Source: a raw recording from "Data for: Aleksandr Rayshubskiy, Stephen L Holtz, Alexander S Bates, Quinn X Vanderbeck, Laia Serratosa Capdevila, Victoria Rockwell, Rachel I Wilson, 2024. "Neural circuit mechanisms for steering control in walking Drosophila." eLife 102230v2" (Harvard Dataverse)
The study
The deposit holds 177 two-photon trials of the Drosophila central complex, 60.5 s each, from four experimental and four control flies. File names suggest that pump puffs (presumably ATP) were meant to activate P-EN1 neurons through the ATP-gated channel P2X2 while E-PG compass neurons were imaged; controls lack the P-EN1 driver. All of this is inferred.

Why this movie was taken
It is one trial (13) of experimental fly 19, not chosen for its content, so it may be uneventful. The living fly is probably tethered on a ball; walking is not shown. Top: green, inferred GCaMP6f in E-PG neurons (brighter when calcium rises); magenta, red detector, source unknown. Bottom: green dF/F of the same field, black-red-yellow-white for 0 to 2.7, relative to each pixel's 20th percentile. 250 frames, 0.242 s each, 0 to 60.5 s. Inferred puffs at 5.6, 14.5, 24.4, 38.8 and 49.1 s; substance, dose and site are unrecorded. Each frame averages 3 volumes of 16 planes, so depths overlap. Smoothed, no motion correction: brain movement can change dF/F. The neuropil is unnamed and may leave the field; scale and orientation unknown.

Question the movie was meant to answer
Does the level or position of the green signal change over the trial, and does any change relate to the puff times?

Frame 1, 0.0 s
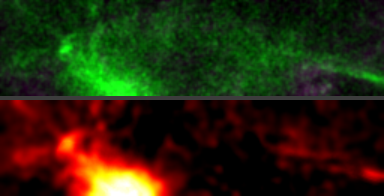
E-PG neurons are the compass cells of the fly's central complex. Other work shows that each samples one wedge of the ring-shaped ellipsoid body and projects to the protocerebral bridge. Recurrent excitation and broad inhibition confine their activity to one "bump", whose position tracks heading. P-EN1 neurons receive E-PG input in the bridge and return it to the ellipsoid body shifted by about one wedge, so when turning makes one side's P-ENs more active, the bump moves. Here, puffed ATP would presumably open P2X2 channels in P-EN1 cells, depolarise them and push the bump to a new position, testing how the fly's steering system responds to a changed heading estimate.

The compass already holds a bump 5.6 s before the first inferred puff. GCaMP is bright in one sector, running off the edge of the field, with dF/F near the top of the scale, while most other neuropil sits near baseline. Because each pixel is scaled to its own low level, this sector must be much dimmer at other times in the trial, through changed activity or brain movement. A small spot beside it and a thin process on the far side, probably neurites, are only modestly raised. The bump's heading cannot be read, since the neuropil and orientation are unknown.

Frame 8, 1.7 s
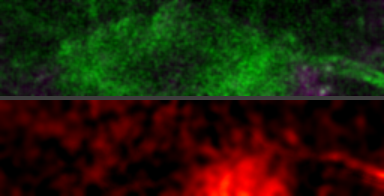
The E-PG bump is relocating between opposite sides of the neuropil within fractions of a second, nearly four seconds before the first inferred puff, so P2X2 activation cannot explain it. GCaMP falls in the original sector and by 0.5 s is strongest on the far side. It then weakens, returns to the first side by 1.2 s, spreads into the upper arch at 1.5 s, and ends on the far side again, at well below its opening level.

The dim centre with activity around it suggests the ellipsoid body, with part of the ring outside the field. If so, the early shifts may have passed through the unseen part and the last over the arch, probably as the fly turned, with P-EN input carrying the bump; jumps between sectors also fit. The far process and red-detector patch barely shift, arguing against large sideways brain movement, though depth movement could still alter brightness.

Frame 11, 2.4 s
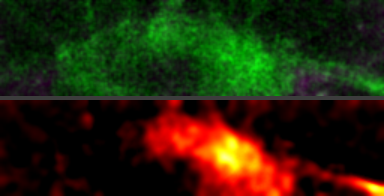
The E-PG bump is rebuilding and then travelling along the ring, still about three seconds before the first inferred puff, so this is probably the circuit's own dynamics. GCaMP rises steeply on the far side from 1.7 to 2.2 s while the opposite side falls to near baseline, as expected if recurrent excitation strengthens one group of wedges and broad inhibition silences the rest. By 2.4 s the peak has moved up the flank and its leading edge has reached the top of the arch, with the lower flank dimming behind it. This stepwise advance through neighbouring sectors supports a sliding bump here, probably carried by P-EN input during a turn.

The far process also brightens strongly from 2.2 s; it may be a neurite bundle from active E-PG cells. However, its strands blur and shift slightly and the red-detector patch fades, so brain movement may contribute. It could not easily produce the ordered advance along the arch.

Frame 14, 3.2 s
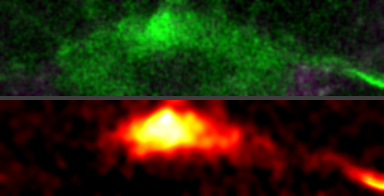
The E-PG bump completes its move onto the crown of the arch and slows there, still more than two seconds before the first inferred puff. At 2.7 s GCaMP has two peaks, crown and upper flank, with a shallow dip between them. By 2.9 s the crown dominates, and by 3.2 s the peak has hardly moved while the flank fades further. Activity therefore seems to pass from one group of wedges to the next, with recurrent excitation probably building the new group as inhibition quiets the old. GCaMP's slow decay and frame averaging would also let the old sector linger, so the double peak does not prove two simultaneous bumps. The slowdown would fit a turn ending, but walking is not shown.

The far process stays bright, and looks sharper, after the flank beside it dims. This weakens my suggestion that it reports activity in that flank; it may carry other E-PG neurites or have moved into focus.

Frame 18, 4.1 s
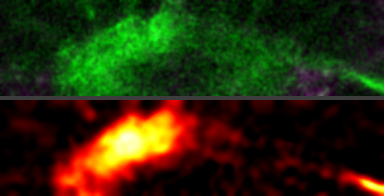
The E-PG bump pauses at the crown of the arch, then moves on in the same direction, down toward the side where it began the trial. GCaMP at the crown strengthens at 3.4 s and holds through 3.6 s, with only a small shift of the peak. The lower flank on the first side is clearly rising by 3.9 s as the crown dims. By 4.1 s the peak has left the crown, and activity stretches down that flank while the opposite one stays near baseline. The earlier slowdown was therefore a pause, not the end of the movement.

P-EN input probably recruited the next wedges, perhaps in a renewed turn, still 1.5 s before the first inferred puff. The elongated bump may combine newly active wedges with slowly decaying calcium signal behind them. The far process blurs and shifts at 3.6 to 3.9 s, so brain movement may exaggerate the flank's first rise, but the process looks sharper again at 4.1 s, when the relocation is clearest.

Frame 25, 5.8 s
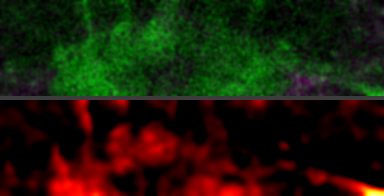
The E-PG bump slides farther down the first flank and then collapses within the visible arch, and the collapse starts before the first inferred puff at 5.6 s. GCaMP is nearly steady on the upper flank through 4.4 s, then shifts downward by 4.9 s as the crown fades. By 5.3 s the signal has dropped sharply, leaving its peak at the field's lower edge, and by 5.8 s only weak activity remains across both flanks. The bump probably continued into the unseen part of the ring, although weaker recurrent drive could also shrink it.

Brain movement is a serious rival here: between 4.9 and 5.3 s the neuropil outline and the far process shift together, so the bright process at 5.8 s need not mean high calcium. The faint rise low on the far flank at 5.8 s could be the bump re-emerging, but one frame after the puff cannot establish a P-EN1 effect.

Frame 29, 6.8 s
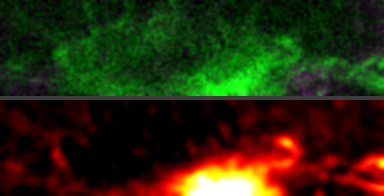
The E-PG bump re-forms low on the far flank and strengthens almost in place, within about a second of the first inferred puff. GCaMP climbs there between 5.8 and 6.1 s, reaches the top of the dF/F scale by 6.3 s, and by 6.8 s has spread up the flank, while the first flank and crown fall to near baseline. Recurrent excitation is probably building one group of wedges as inhibition silences the others. The timing suits P2X2-driven P-EN1 input, but a bump already sliding down the first flank before the puff could also have re-emerged here after crossing the unseen part of the ring, and a similar build-up occurred unpuffed near 2 s.

The neuropil outline now moves little and the raw GCaMP rises too, so brain movement is unlikely to explain this growth. A hooked process on the outer flank brightens in step, probably as neurites of the active E-PG cells fill with calcium.

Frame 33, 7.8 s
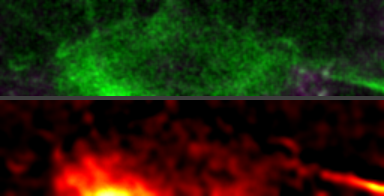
The E-PG bump leaves the far flank and re-forms low on the first flank, about two seconds after the inferred puff. GCaMP on the far flank holds through 7.0 s, then falls to near baseline by 7.8 s. The first flank rises from 7.3 s, dominates by 7.5 s and spreads upward. At 7.3 to 7.5 s both sides are active, while the crown stays quiet. The bump therefore either jumped, with one group of wedges inhibiting the other, or slid through the unseen part of the ring; calcium decay may prolong the overlap.

This returns activity to roughly where it was before the puff. In other work, flies turned to bring a P-EN1-displaced bump back, but similar side switches occurred here unpuffed, so a natural turn fits too.

The hooked process dims with the far flank, supporting a link to those E-PG cells. The far process sharpens, suggesting slight depth movement, though that would not easily produce this reciprocal exchange.

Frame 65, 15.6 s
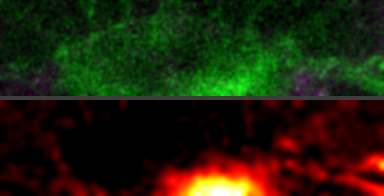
The E-PG bump holds the first flank for about four seconds, flickers weakly between sectors, and then appears strongly low on the far flank just after the second inferred puff. GCaMP extends up toward the crown from 8.3 to 9.9 s and withdraws down the flank by 11 s, as if small turns had been reversed. At 12.4 s the far flank briefly exceeds the first, unpuffed but at about half the strength of the first post-puff peak, and by 13.6 s only weak patches remain on the first flank and crown. Drive may have dropped, as other work reports when flies stand still, or the bump may have been partly out of view.

Activity low on the far side is rising by 14.8 s and saturates the dF/F scale from 15.3 to 15.6 s, with the first flank dark, probably through broad inhibition. Both puffs have now been followed within about 0.4 s by a strong rise here, which strengthens the case for P2X2-driven P-EN1 input setting the bump's position. Two spontaneous coincidences remain possible. The far process shifts and splits, so the brain moved, but the reciprocal exchange is also clear in raw GCaMP.

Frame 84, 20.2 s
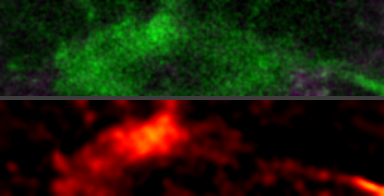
The E-PG bump loses strength on the far flank, seems to drift weakly over the arch, and re-forms between the crown and upper first flank about 5.7 s after the second inferred puff. GCaMP falls by 16.5 s, partly recovers slightly higher on the flank at 17.0 to 17.3 s, then fades again. At 18.5 s two weak patches stand on the upper far flank and crown, and by 18.7 to 19.0 s the crown and low first flank hold what remains, while the lower ring stays dark. A dim slide over the crown is therefore more likely than a return through the lower ring, although the signal is too weak to show it continuously.

P-EN1 drive probably wanes as ATP clears, leaving too little excitation to hold a strong bump; a pause in walking could do the same. The crown region then stays weak through 19.9 s and rises steeply at 20.2 s, as expected if recurrent excitation amplifies one group of wedges. As after the first puff, activity leaves the far flank and returns toward the first side, but more slowly and higher on the arch.

The brain shifts for about half a second before 20 s, but raw GCaMP also rises at the crown after it has settled.

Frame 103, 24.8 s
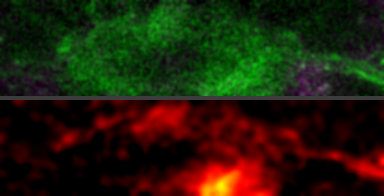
The E-PG bump holds the crown with fluctuating strength, broadens toward the far side, then appears strongly low on the far flank within about 0.4 s of the third inferred puff (24.4 s). GCaMP at the crown peaks at 20.4 s, sags to half by 21.1 s and rebuilds to saturate the dF/F scale at 22.4 s while both lower flanks stay nearly dark, consistent with recurrent excitation and broad inhibition. By 23.5 s it has dropped to about a quarter, then recovers partly by 24.3 s, with activity reaching from the crown onto the upper far flank.

That recovery and lean toward the far side precede the puff, so a natural slide may already have begun. At 24.8 s, however, the crown stays weakly active and a dimmer gap separates it from the new peak, which looks more like a jump. The bump started here from the crown rather than the first flank, yet reached the same sector as before; this further supports P2X2-driven P-EN1 input placing it there. The far process splits and shifts at 24.8 s, so the brain moves, but raw GCaMP also brightens in the new sector.

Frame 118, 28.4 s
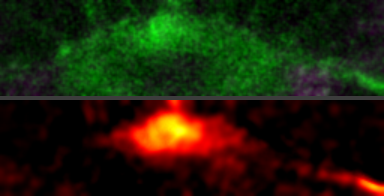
The E-PG bump grows to full strength low on the far flank, then slides back up the arch to the crown, where it stood before the third puff. By 25.3 s GCaMP saturates the dF/F scale there and the remaining crown activity has gone, which strengthens the case for a jump: new wedges build while inhibition extinguishes the old ones. The bump holds until about 26.0 s, climbs the flank by 26.7 s, and has two peaks, upper flank and crown, at 27.7 s. By 28.4 s the crown dominates and the flank is nearly dark.

The abrupt displacement and ordered return, within four seconds of the puff, fit P2X2-driven P-EN1 input followed by a corrective turn toward the original heading. However, walking is not shown, and a similar climb occurred unpuffed near 2.4 to 3.2 s. The hooked process brightens and fades with the lower flank, again linking it to those cells. The far process stays bright regardless, so it does not simply report that flank.

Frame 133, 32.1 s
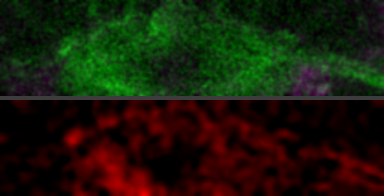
The E-PG bump strengthens at the crown, stretches back toward the far flank, then collapses, all between puffs and so probably through the circuit's own dynamics. GCaMP saturates the dF/F scale at the crown from 29.2 to 30.1 s while both lower flanks stay dark, consistent with recurrent excitation and broad inhibition. By 30.9 s a second peak stands on the upper far flank, as if P-EN input were recruiting the next wedges. The slide is not completed: by 31.6 s activity is weak from crown to flank, and by 32.1 s only a faint rise remains low on the first flank.

Drive may have dropped, perhaps in a walking pause, or the bump may be re-emerging on the first side. Thin strands along both outer margins brighten with the crown, and the far process blurs and splits at 32.1 s, so depth movement may exaggerate the rise and the collapse. The double peak is also visible in raw GCaMP. This unpuffed excursion shows that a shift toward the far side alone does not indicate P-EN1 activation.

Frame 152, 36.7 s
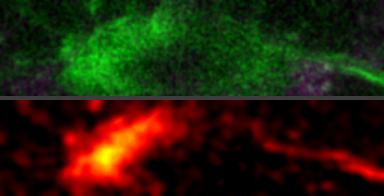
The E-PG bump rises moderately on the far flank and then travels weakly over the arch to the first flank, all between puffs, so the compass is probably shifting on its own. GCaMP lingers weakly on the first flank at 32.8 s, then brightens on the far flank at 33.5 s. By 34.2 to 34.4 s the activity has climbed that flank, by 34.6 to 35.1 s it is weak around the crown, and from 35.4 s it is strongest on the first flank. The low part there is moderately bright by 36.0 s, and by 36.7 s the peak has moved back up, with activity reaching the crown. This ordered passage suggests that P-EN input recruits neighbouring wedges in turn, probably during a turn and then a reversal, while inhibition keeps the far flank dark.

The far-flank rise, about nine seconds after the last puff, shows that the bump reaches this sector without a fresh puff, although at roughly half or less of the strength seen after puffs.

Thin marginal strands and the far process sharpen from 33.2 to 34.2 s, suggesting depth movement, but raw GCaMP also rises and falls on each flank in sequence.

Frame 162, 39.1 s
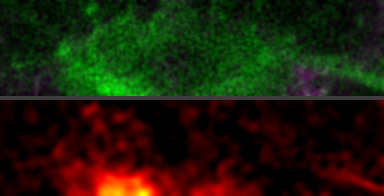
The E-PG bump withdraws from the crown, weakens on the first flank, then appears strongly at its lower end within about 0.3 s of the fourth inferred puff (38.8 s). GCaMP stretches from flank to crown until 37.4 s, but by 37.9 s the upper part has gone, and by 38.6 s only a faint remnant remains. The retreat and fading therefore precede the puff, perhaps through a turn reversal or falling drive.

By 39.1 s activity is bright against the field's lower edge, with a much weaker rise low on the far side. P2X2-driven P-EN1 input may be building new wedges, but this is not the far-flank sector seen after earlier puffs. The bump could instead be sliding on along the largely unseen lower ring. The far process blurs and dims, so brain movement may contribute, although raw GCaMP also brightens locally. One post-puff frame cannot separate these explanations.

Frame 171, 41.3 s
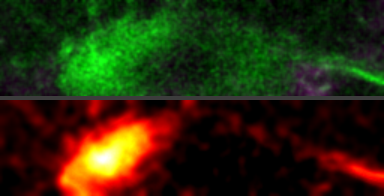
The E-PG bump swings along the lower ring to the far side within about 0.8 s of the fourth inferred puff, then reverses and climbs the first flank. GCaMP has two peaks along the field's lower edge at 39.4 s and is strongest low on the far side from 39.6 to 39.8 s, saturating the dF/F scale there. By 40.3 s the first side dominates again, by 40.6 s it is at full strength, and by 41.3 s the bump stretches up that flank while the far side is dark.

The bump thus reaches the lowest part of the ring as strongly as after the earlier puffs, centred slightly nearer the midline, and stays about one second rather than longer. The rise also begins within about 0.4 s, as before. P2X2-driven P-EN1 input may have pulled it there, with a corrective turn or waning drive letting it return, but a natural back-and-forth turn fits too.

The bridging activity supports passage through the mostly hidden lower ring. The far process splits and the marginal strands sharpen at 39.4 to 39.8 s, so brain movement probably exposed more of that arc, but it would not easily explain the side-to-side exchange, also seen in raw GCaMP.

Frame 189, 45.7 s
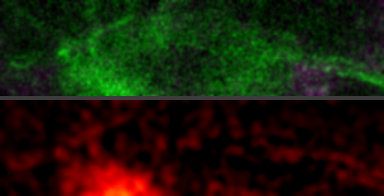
The E-PG bump loses most of its strength, wanders up to the crown and back, and ends low on the first flank, so the compass keeps a weak bump at low drive rather than a fixed one. GCaMP falls to less than half of its 40.6 s level by 42.0 s and is weaker still by 42.8 s, about four seconds after the fourth puff, while the far flank stays dark. Other work reports weaker but persistent bumps when flies stand still, so a walking pause is probable; waning P-EN1 drive fits too.

The weak bump moves to the upper first flank and crown at 43.7 to 44.0 s, is sliding down again by 44.2 s, and has its strongest point low on the flank by 44.5 s. By 45.4 s it has partly recovered there, and by 45.7 s the upper part has gone, leaving activity against the field's lower edge. These small shifts in neighbouring wedges probably reflect P-EN-driven movement, the last toward the hidden lower ring, with no fresh puff. Marginal strands sharpen and the far process dims at 45.7 s, so depth movement may exaggerate the retreat.

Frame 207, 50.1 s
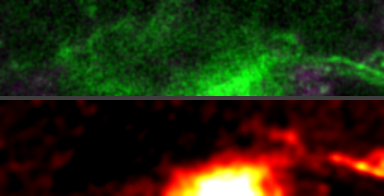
The E-PG bump passes weakly through the lower ring to the far flank, nearly dissolves, and then returns to that flank at full strength just after the fifth inferred puff (49.1 s). At 46.4 s GCaMP lies along the lower edge, strongest near the midline; it dims at 46.9 s, then stands moderately on the far flank at 47.4 to 47.6 s while the first flank is dark. The movement begun at 45.7 s therefore carried through without a puff. By 48.6 s only a faint remnant is back on the first flank, and at 49.3 s activity is weak and scattered. By 49.6 s the far flank is bright, and by 49.8 to 50.1 s it saturates the dF/F scale, about three times the unpuffed level two seconds earlier.

With no clear slide under way at the puff, this is one of the better cases for P2X2-driven P-EN1 input recruiting these wedges, amplified by recurrent excitation while inhibition silences the rest. All five puffs have now been followed within about half a second by a rise in the low far part of the ring. The fly could instead have been startled into walking. The hooked process brightens again; the far process sharpens, so the brain probably moved, but raw GCaMP rises strongly too.

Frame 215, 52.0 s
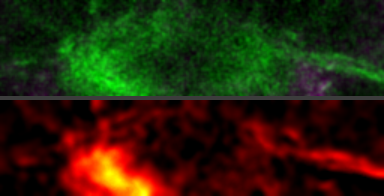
The E-PG bump moves from the far flank to the first flank between about 1.9 and 2.9 s after the fifth inferred puff, but it reverses once on the way. GCaMP holds strongly on the far flank through 50.8 s. By 51.0 s both low flanks are active and the first has the brighter peak, yet by 51.5 s the far flank is back near full strength and the first is almost dark. Both are active again at 51.8 s, and by 52.0 s the far flank is nearly dark and the bump climbs the first flank.

Slow calcium decay alone would not produce such a full recovery. The two groups of wedges may be competing under broad inhibition, with lingering P-EN1 drive restoring the far group once more, or a bump in the hidden lower ring may have swung back before completing its passage.

This resembles the return after the first puff. Waning P-EN1 drive, perhaps with a corrective turn, could explain it, though unpuffed exchanges also occurred. The brain shifts slightly and thin marginal strands sharpen at 51.0 to 51.3 s, so movement may exaggerate the overlap, but raw GCaMP shows the reversal and the final switch too.

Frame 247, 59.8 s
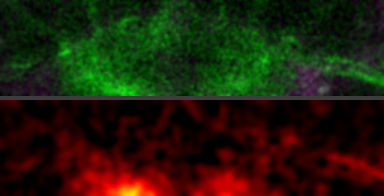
The E-PG bump keeps switching sides, passes weakly over the crown, rebuilds along the first flank and slides into the lower ring, all 3 to 11 s after the last inferred puff, so increasingly under the circuit's own dynamics. From the first flank at 52.2 s, GCaMP favours the far flank at 52.7 s, the first at 53.2 s and the far flank again at 53.5 s, each exchange weaker than those just after the puff; lingering P-EN1 drive or a turning fly could cause this. Weak activity then stands at the crown at 54.9 to 55.4 s and nearly fades by 55.9 s, perhaps in a walking pause. From 56.6 to 58.3 s a moderate, elongated bump reaches from low first flank to crown, waxing and waning, while the far flank stays dark. By 58.8 s only its low end remains, and by 59.8 s it peaks at the field's lower edge with a weaker patch low on the far side.

The two patches at 59.8 s resemble the pattern 0.3 s after the fourth puff, but that response then grew much stronger. Over the trial, bump strength and position change constantly; the strongest low far-side activity follows all five puffs. The far process dims, so depth movement may contribute.

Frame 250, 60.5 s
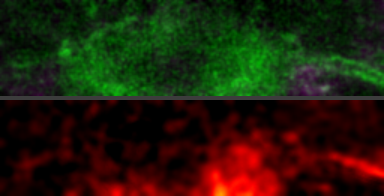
The E-PG bump crosses from the low first flank to the far flank as the trial ends, about 11 s after the last inferred puff, so fresh P2X2 activation probably does not drive it. GCaMP switches sides by 60.0 s, falls to similar weak levels on both at 60.3 s, joined along the field's lower edge, then favours the far flank again at 60.5 s and spreads up it. This fits a bump passing through the mostly hidden lower ring, with P-EN input recruiting far-side wedges, perhaps during a turn.

The back-and-forth is less secure: the thin strand along the first side's outer margin sharpens at 60.0 and 60.5 s, when the far flank is strongest, so depth movement may exaggerate it, although raw GCaMP also changes.

The bump thus reaches the far flank within a second without a puff, if below the saturating levels after most puffs. Speed and location alone cannot establish a P-EN1 effect; the repeated timing after puffs remains suggestive and needs controls.

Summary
E-PG neurons hold the fly's heading estimate as one bump of activity. In other work, recurrent excitation sustains it, inhibition confines it, and P-EN input moves it during turns (PMC5440168). Here GCaMP suggests a mostly single bump on a partly hidden ring, probably the ellipsoid body. Before any puff, the bump switched sides (0 to 1.7 s), then slid over the crown to the first flank (2.2 to 4.9 s) and collapsed (5.3 s). After each of the five inferred puffs (5.6, 14.5, 24.4, 38.8 and 49.1 s), activity in the low far part of the ring rose within about 0.3 to 0.4 s and peaked 0.8 to 1.3 s after the puff; after the fourth it was nearer the midline and lasted only about a second. The bump later returned to the first flank (7.5, 40.3, 52.0 s) or crown (20.2, 28.4 s). Between puffs it also moved, weakened and rebuilt, reaching the far flank more weakly at 12.4, 33.5, 47.5, 53.5 and 60.0 s. Walking may have driven much of this, but is not shown.

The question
Yes for level and position: E-PG activity peaks on the first flank at 0.0 and 40.6 s, on the crown at 3.4 and 29.5 s, and on the far flank at 6.8 and 25.3 s. A relation to the puffs is well supported within this trial. Mean dF/F in the low far part of the ring peaked at 1.5 to 2.0 after every puff, against about 1.0 or less in unpuffed rises (1.4 at 51.5 s, within the fifth response), and fewer than one in 1,000 sets of five random times gave post-puff levels as high. In a second trial of the same fly, all five puffs were likewise followed by a strong far-flank rise. In one trial of a control fly, nine puffs gave no time-locked rise, though its ring was differently framed. This fits P2X2-driven P-EN1 input placing the bump, but one fly, one control trial, brain movement and unseen walking leave the cause unproven, and the bump can reach this sector unpuffed.

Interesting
1. The bump started from the first flank, the crown or almost nothing, yet each puff sent it to nearly the same low far sector. A fixed destination suits a puff exciting one local group of P-EN1 cells better than a startled turn, which should rotate the bump from wherever it was. Confidence is moderate. Move the puff site along the bridge and ask whether the destination moves with it, with walking recorded.

2. Activity jumped to the far flank across a dimmer gap (24.8 s), but returned in order up the flank to the crown (26.7 to 28.4 s). Strong local input may create a new bump, whereas turning slides it back. Confidence is moderate for the pattern, low for the cause. Image the whole ring faster, in experimental and control flies.

3. After a steep drop at 42 s a weak bump persisted on the first side, drifting to the crown (43.7 to 44.0 s) and back, so strength and position may be partly separable, with a weak bump holding heading loosely during rest. Confidence is low. Compare bump strength and drift in standing and walking flies, using a calcium-insensitive marker to exclude depth movement.

